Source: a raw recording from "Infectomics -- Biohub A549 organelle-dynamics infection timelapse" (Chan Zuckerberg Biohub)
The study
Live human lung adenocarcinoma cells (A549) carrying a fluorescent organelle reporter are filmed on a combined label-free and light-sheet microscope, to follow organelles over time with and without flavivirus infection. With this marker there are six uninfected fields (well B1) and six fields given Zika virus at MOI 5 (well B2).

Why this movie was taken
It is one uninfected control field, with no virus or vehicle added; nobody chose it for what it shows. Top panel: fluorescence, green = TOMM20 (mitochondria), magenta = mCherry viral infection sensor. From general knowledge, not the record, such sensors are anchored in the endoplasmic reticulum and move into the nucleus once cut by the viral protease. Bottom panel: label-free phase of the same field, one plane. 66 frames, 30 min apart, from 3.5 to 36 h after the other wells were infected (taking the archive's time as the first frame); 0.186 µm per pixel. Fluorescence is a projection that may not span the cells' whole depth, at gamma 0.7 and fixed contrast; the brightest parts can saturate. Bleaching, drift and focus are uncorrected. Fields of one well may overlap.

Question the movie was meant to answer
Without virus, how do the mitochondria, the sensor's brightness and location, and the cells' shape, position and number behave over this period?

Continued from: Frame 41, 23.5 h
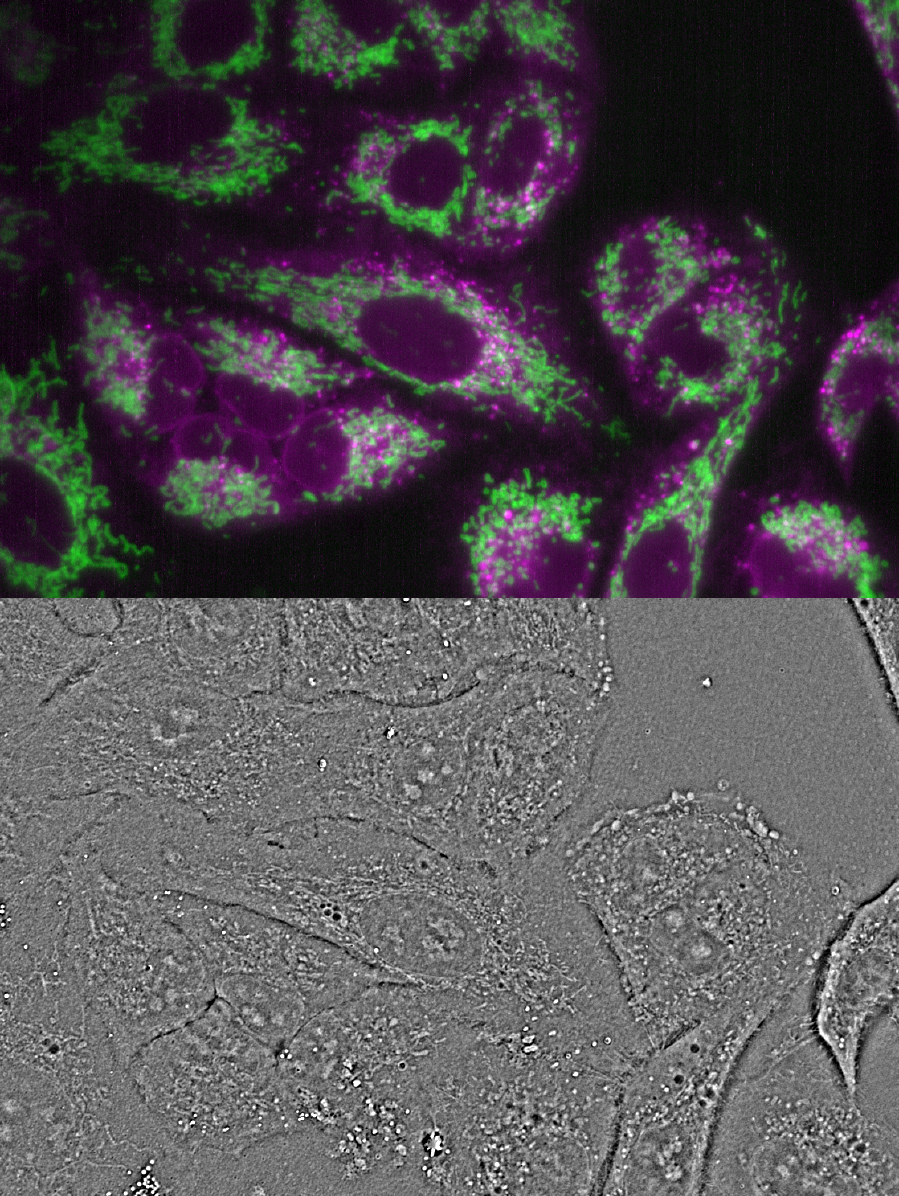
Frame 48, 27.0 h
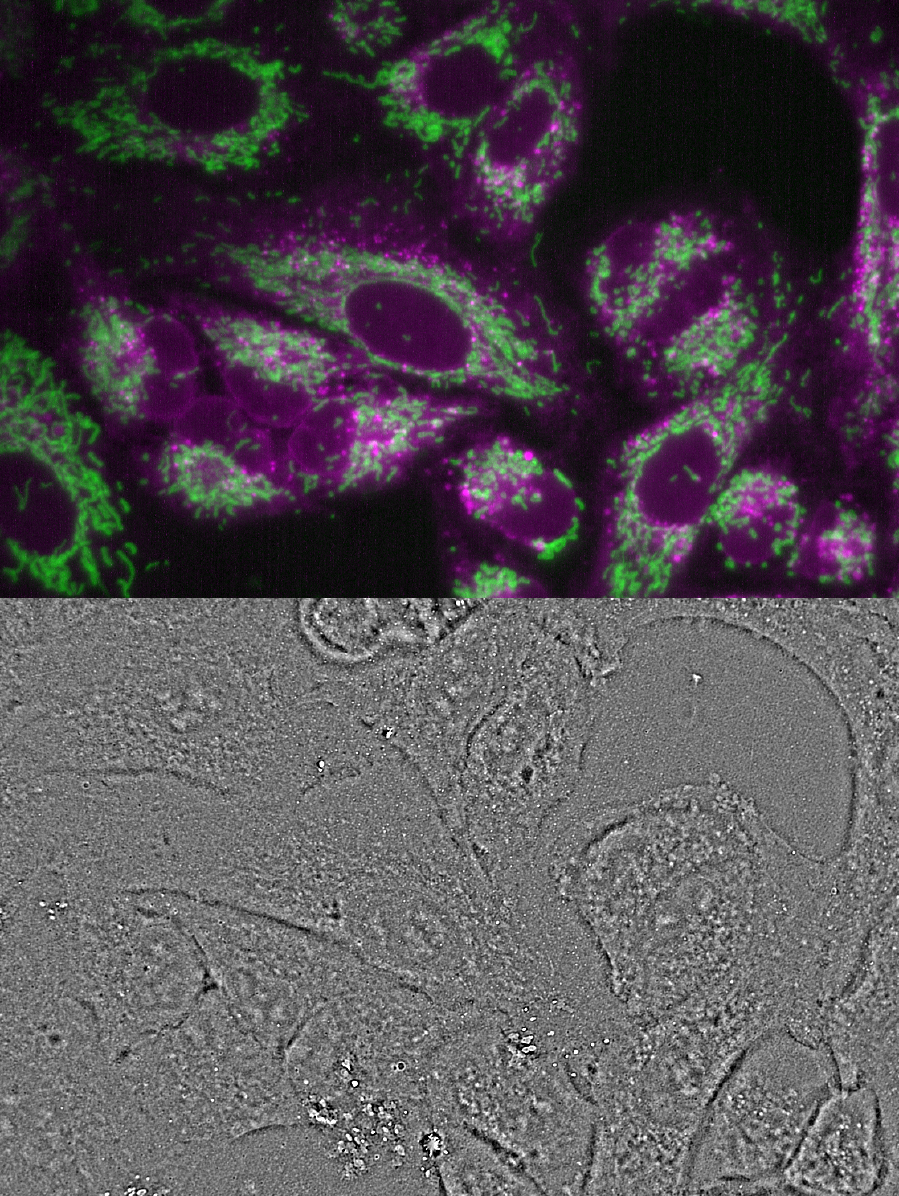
Two more cells divide almost in step, one on each side of the elongated cell. The one farther from the gap is flat at 24.5 h and a sphere by 25.0 h, and at 25.5 h its mitochondria ring a dark core. By 26.0 h it has split, with one daughter near the field's border. The other, probably the cell that began with two nuclear profiles, is flat at 25.5 h, spherical at 26.0 h and two daughters by 26.5 h, so rounding and cleavage take about an hour. Another cell at the border is round by 26.5 h, probably also mitotic, but it is partly out of view. Sensor puncta again gather centrally in new daughters, without consistent nuclear brightening.

The small cell that left the island exits the field. A broad cell then spreads in from across the gap, its smooth, concave margin meeting the island and enclosing the remaining bare space. Such arcs often form under actomyosin tension between adhesions. Between the two packed edge nuclei a border is again clear at 24.5 h, supporting two cells.

The elongated cell's nucleus advances about 17 µm toward the edge, and its mitochondrial bundle shortens and broadens, probably as actomyosin or microtubule motors move the cell body into its leading process.

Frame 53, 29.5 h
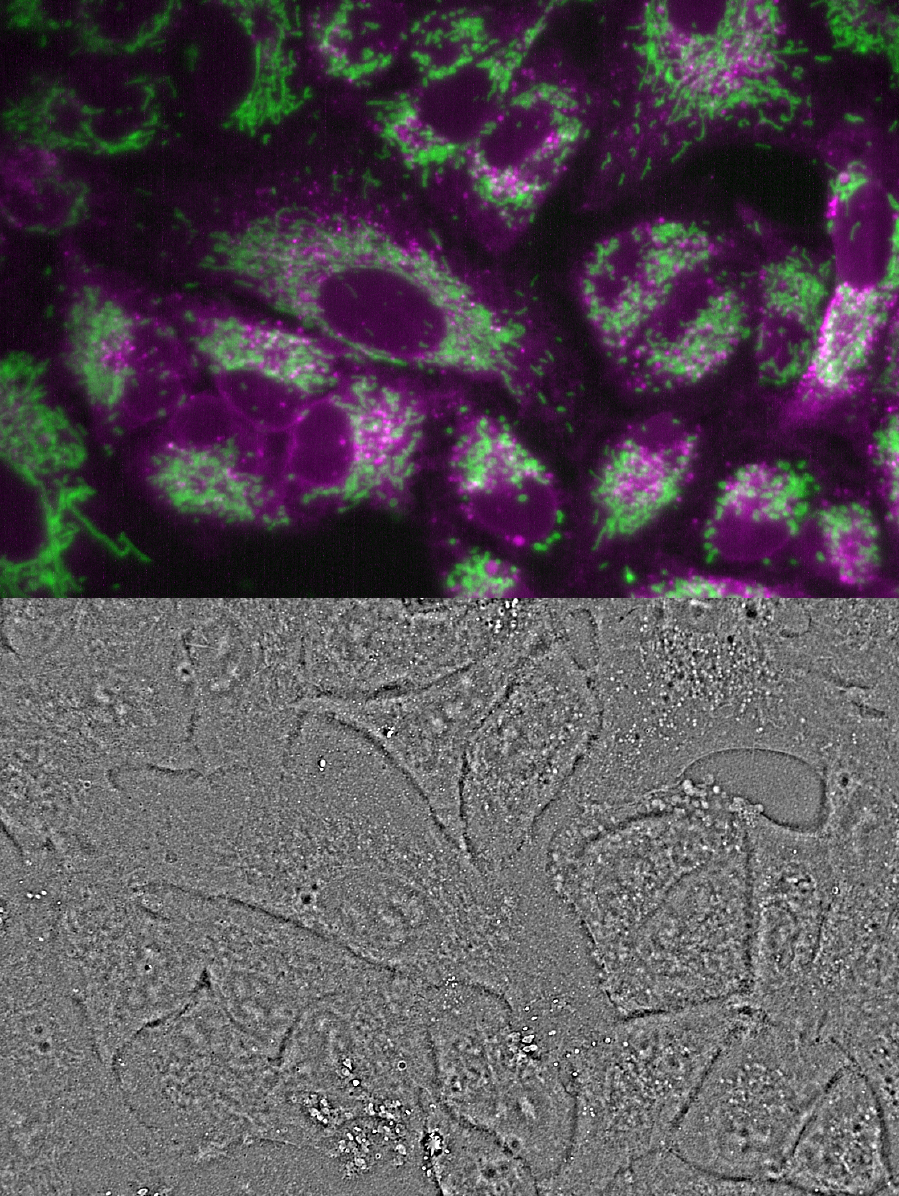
The elongated cell divides along its long axis. It is flat at 27.5 h with an intact nucleus. By 28.0 h the nuclear outline is gone and mitochondria scatter through it, fitting nuclear envelope breakdown. At 28.5 h it cleaves into two small spheres, and by 29.0 h the daughters have spread apart, one squeezed beside the paired edge cells and the other behind. Spindles often align with a cell's long axis, and the one-sided bundle is divided up. The paired edge cells do not divide; their outer margin beads, and a border still shows between their nuclei at 28.0 h.

A broad cell on the side of the island away from the gap also divides. It is flat at 27.5 h, rough-edged with two mitochondrial clumps at 28.0 h, and by 28.5–29.0 h a new border separates two flat cells with their own nuclei. The round border cell gives way to flat cells with two networks, supporting mitosis.

A granule-rich cell spreads in behind a ruffled margin, shrinking the gap from about 37 µm to 22 by 12 µm. The narrow cell across the gap has bright cytoplasmic sensor, probably from its thickness, and a comparatively dim nucleus, so no cleavage-like relocation appears.

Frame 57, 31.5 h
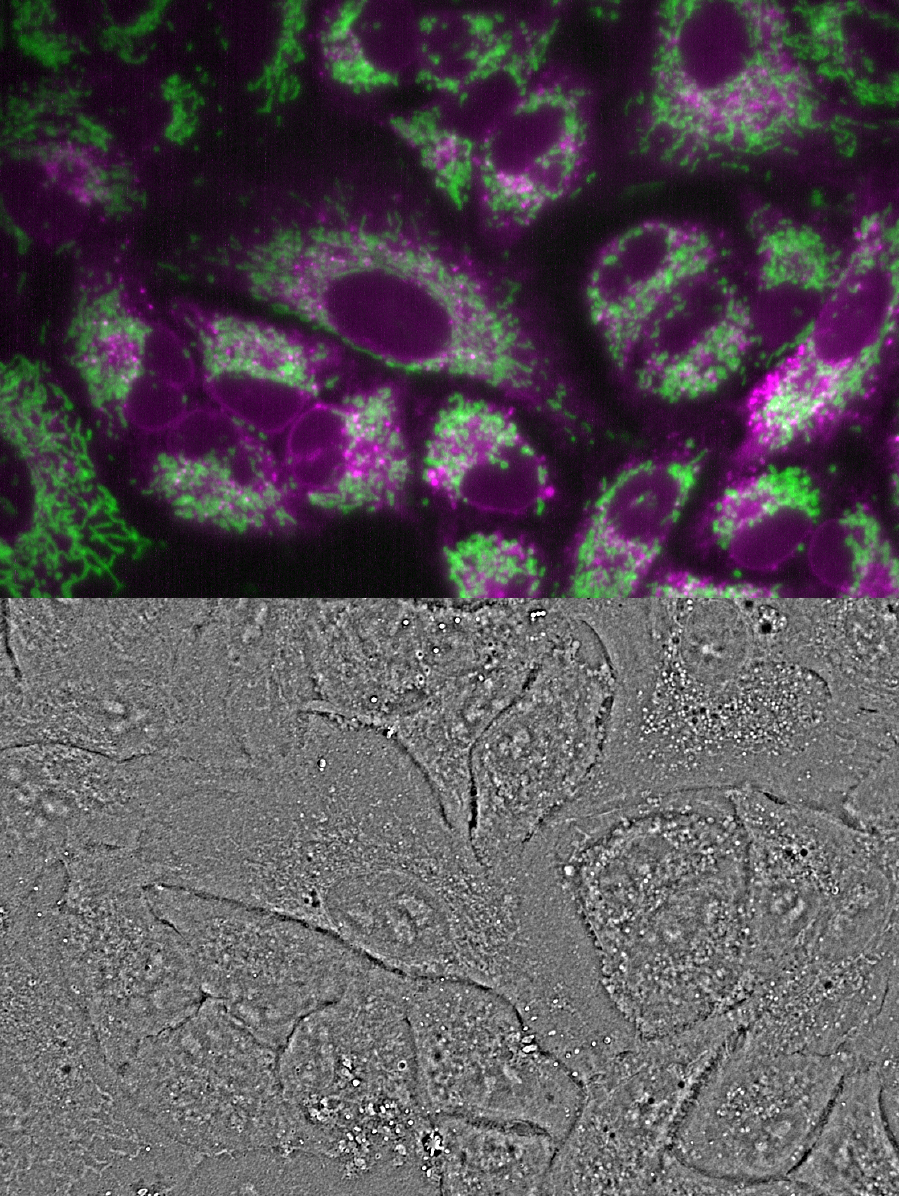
The island seals its last visible gap: between 29.5 and 31.0 h the granule-rich cell and its neighbours narrow the bare pocket from about 22 by 12 µm to a small remnant, and by 31.5 h phase shows only a cell border there. Few mitochondria lie in the sealed area, so thin lamellae, probably driven by actin, closed it ahead of the organelles.

The elongated cell's daughters respread along different paths. The one behind lengthens from 30.5 h and sends tubules around its nucleus into a pointed tip, as microtubule transport would allow. The one beside the paired edge cells instead gathers its mitochondria to one side, uncovering its nucleus by 31.5 h. The edge pair keeps its two nuclei, separate mitochondrial baskets and beaded margin, without rounding or dying.

The narrow cell broadens as its sensor puncta crowd one flank, but its nucleus stays dimmer than that cytoplasm. Nuclear rims persist in the cluster, still fitting uncut sensor. At the border beyond the granule-rich cell, another cell turns sharply outlined at 30.5 h and rough-edged at 31.0 h, then flattens. That sequence suggests one more division, though it is mostly out of view.

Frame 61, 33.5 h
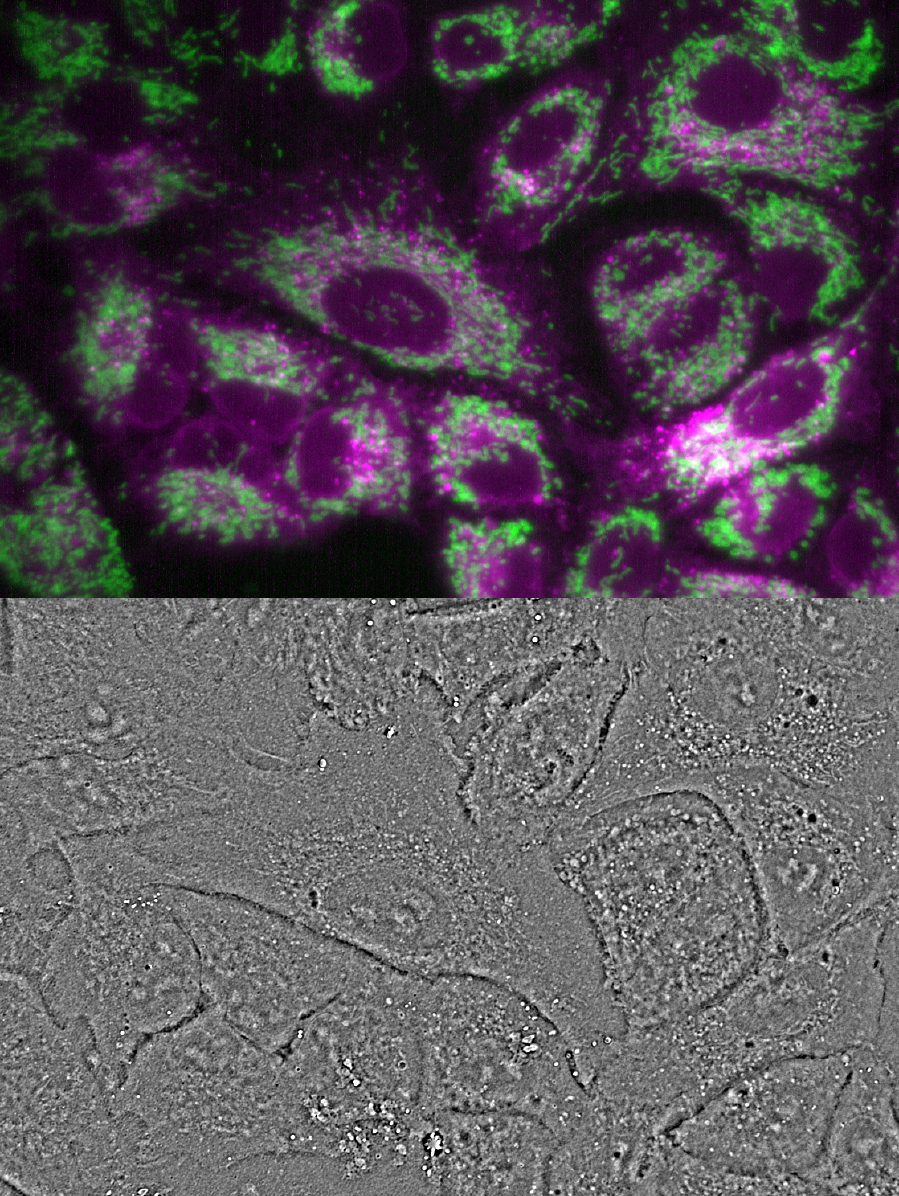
The bright-sensor narrow cell migrates past the paired edge cells, its nucleus moving roughly 20 µm in 2 h. The flank where its puncta had gathered proves to be its front: mitochondria and puncta mass ahead of the nucleus, while the rear draws out into a thin tail by 33.5 h. Actin-driven protrusion and actomyosin contraction at the rear probably move it. Its nucleus remains dimmer than the crowded cytoplasm, so the bright signal does not suggest sensor cleavage.

As it leaves, the edge pair's other neighbour spreads its mitochondria from a cap into a crescent around its nucleus. The pointed cell ahead withdraws its tip, perhaps through contact repulsion. The granule-rich cell sends long tubules along its thin margin from 32.0 h, probably along microtubules.

Mitochondria become visible over several separate nuclei and sensor rims fade together, so a focus shift may contribute. No division or death is evident, and both edge-pair nuclei remain.

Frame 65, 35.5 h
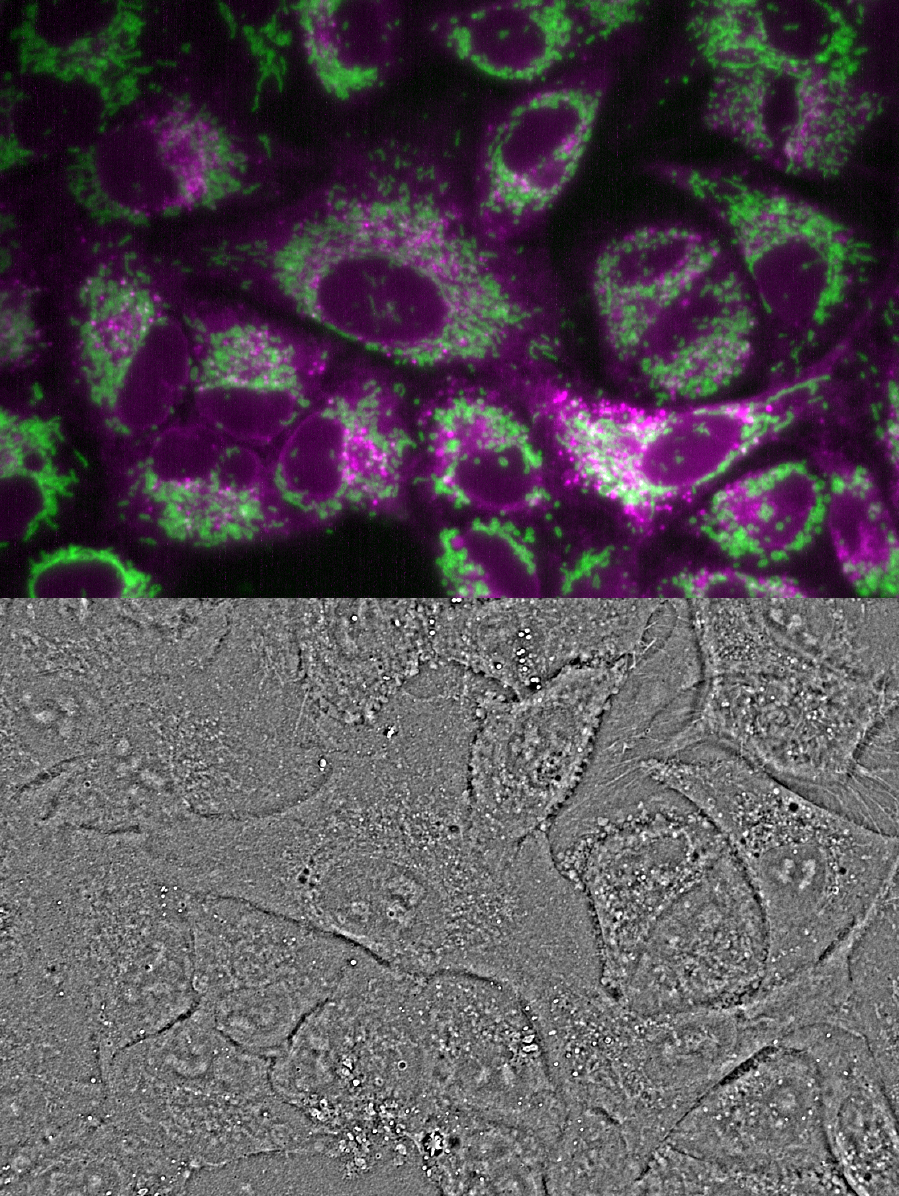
The broad, granular cell above the paired edge cells probably enters mitosis between 35.0 and 35.5 h. Its wide margin collapses to a sharp border trailing fine retraction fibres, and its mitochondria shorten around a narrow dark core where a large nucleus had been, plausibly the aligned chromosomes. No split is visible yet. A neighbour points a mitochondria-filled tip toward the vacated space.

Another division occurs at the field's border, beside the four-cell cluster: the cell is spherical at 34.0 h, and two separate mitochondrial networks have replaced it by 34.5 h.

The bright-sensor cell advances its nucleus about 20 µm in 2 h, and its front widens into a fan that spreads its puncta and mitochondria. Its nucleus stays dimmer, so sensor shows no cleavage-like relocation even late without virus. A border again separates the two edge-pair nuclei from 34.0 h, so these are two apposed cells.

Many mitochondria in the edge pair and lower cells are hollow circles, fitting outer-membrane TOMM20 on swollen or ring-shaped organelles. Such circles were present in these cells by 7.0–10.5 h, and are easier to resolve now that less of the TOMM20 signal saturates. This shape is therefore part of the uninfected background, though culture or light stress remains possible.

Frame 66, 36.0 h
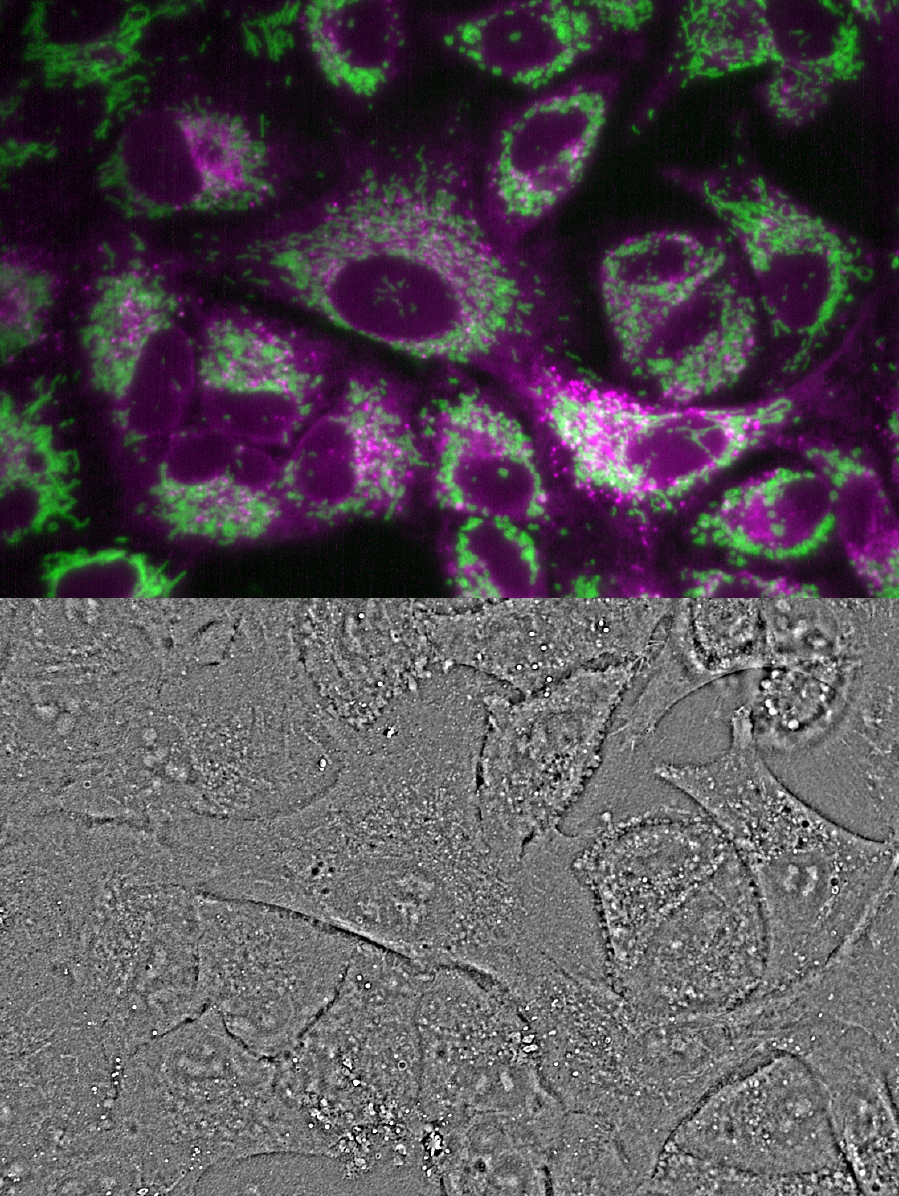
The granular cell completes its division within half an hour, confirming the mitosis suspected at 35.5 h. Two small rounded daughters, each with short mitochondria and sensor puncta, now lie on either side of where the dark core was. That core was therefore probably the metaphase plate, with cleavage running along it. Their rounding leaves wide, nearly organelle-free spaces bounded by smooth arcs, and the neighbour below keeps a thin process reaching toward one daughter.

The bright-sensor cell pulls in its rear: tail mitochondria retreat about 7 µm and fold into a hairpin, while its nucleus advances only about 2 µm. Rear adhesions probably release as actomyosin contracts. Its nucleus stays dimmer than the cytoplasm.

Hollow mitochondria persist in the paired edge cells and the cells below them, whereas the neighbour beside the pair keeps long tubules, so the shape varies between cells. The border between the two edge nuclei remains visible. At the end, this uninfected field is still dividing and migrating, with no clear death and no sustained nuclear sensor rise.

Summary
These uninfected A549 cells form an epithelial sheet that spreads by actin-driven migration, likely loosening and remaking contacts, while division fills the space. The loose island at 3.5 h moves toward bare substrate, and cells from across the gap join from about 21 h. The last visible pocket closes by 31.5 h, although rounding at 35.5–36.0 h opens organelle-poor spaces again.

At least nine divisions occur, with daughters visible by 7.5, 16.5, 19, 26, 26.5, 28–28.5 (two cells), 34.5 and 36 h, and probably two more at the field's border near 27 and 31 h. Rounding to cleavage takes about an hour, whereas flattening takes several. Mitochondria shorten and ring the probable chromosomes in mitosis, are shared between daughters, then extend again as the daughters spread. In interphase they follow cell shape: aligned in narrow cells, massed ahead of the nucleus in migrating ones, and capped or ring-like in compact ones. Sensor puncta, probably lysosomal, move with the cytoplasm and gather centrally in new daughters. No clear death occurs.

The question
The movie answers this partly. Without virus, the sensor stays mainly cytoplasmic; over the large spread cell's nucleus it varies with focus and ends where it began. Faint nuclear signal, nuclear rims (throughout) and one cell with bright cytoplasm and a dimmer nucleus (29.5–36.0 h) define the background. In a Zika-infected field of the same experiment, sensor fills several nuclei by 21 h, the brightest about twice as bright as any nucleus measured here. Uninfected cells with a similar dengue reporter also showed no nuclear rise [PMC9640912]. Cell shape and position change continually, and number rises through division and immigration, with some departures. Mitochondria vary between cells, and hollow forms are present from 7–10.5 h onward, so they are not a late change. Gradual brightness trends remain unresolved: the fields compared share abrupt baseline steps near 9 and 18.5 h, and the fading of the brightest TOMM20 signal, also seen in another control field, could be bleaching or spreading. One field cannot give population rates or, alone, show infection's effects.

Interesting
1. Two neighbours with facing nuclei and outward mitochondria (3.5, 10.5 h) divide about 2.5 h apart, and their four descendants largely restore that arrangement (23.5–36.0 h). Cell contacts may set organelle polarity. The pattern is fairly certain, its cause is not. Label centrosomes and Golgi, then block E-cadherin.

2. The large spread cell never visibly divides in 32.5 h, while its nuclear outline grows by roughly 30% and its long tubules give way to shorter mitochondria (10.5 versus 36.0 h). It could be arrested, polyploid or slow-cycling. I am moderately sure of the pattern. Use a FUCCI reporter, DNA content and a senescence stain.

3. Two edge cells, separately outlined at 10.5 h, pack into one apparent outline with two nuclei by 23.5 h, yet a border reappears between the nuclei at 24.5, 28.0 and 34.0–36.0 h, and neither divides. Tight apposition or overlap therefore fits better than fusion or binucleation; I am fairly sure of the border, less so of its depth, because phase shows one plane. Track membrane and nuclear labels, and mix two differently labelled populations.

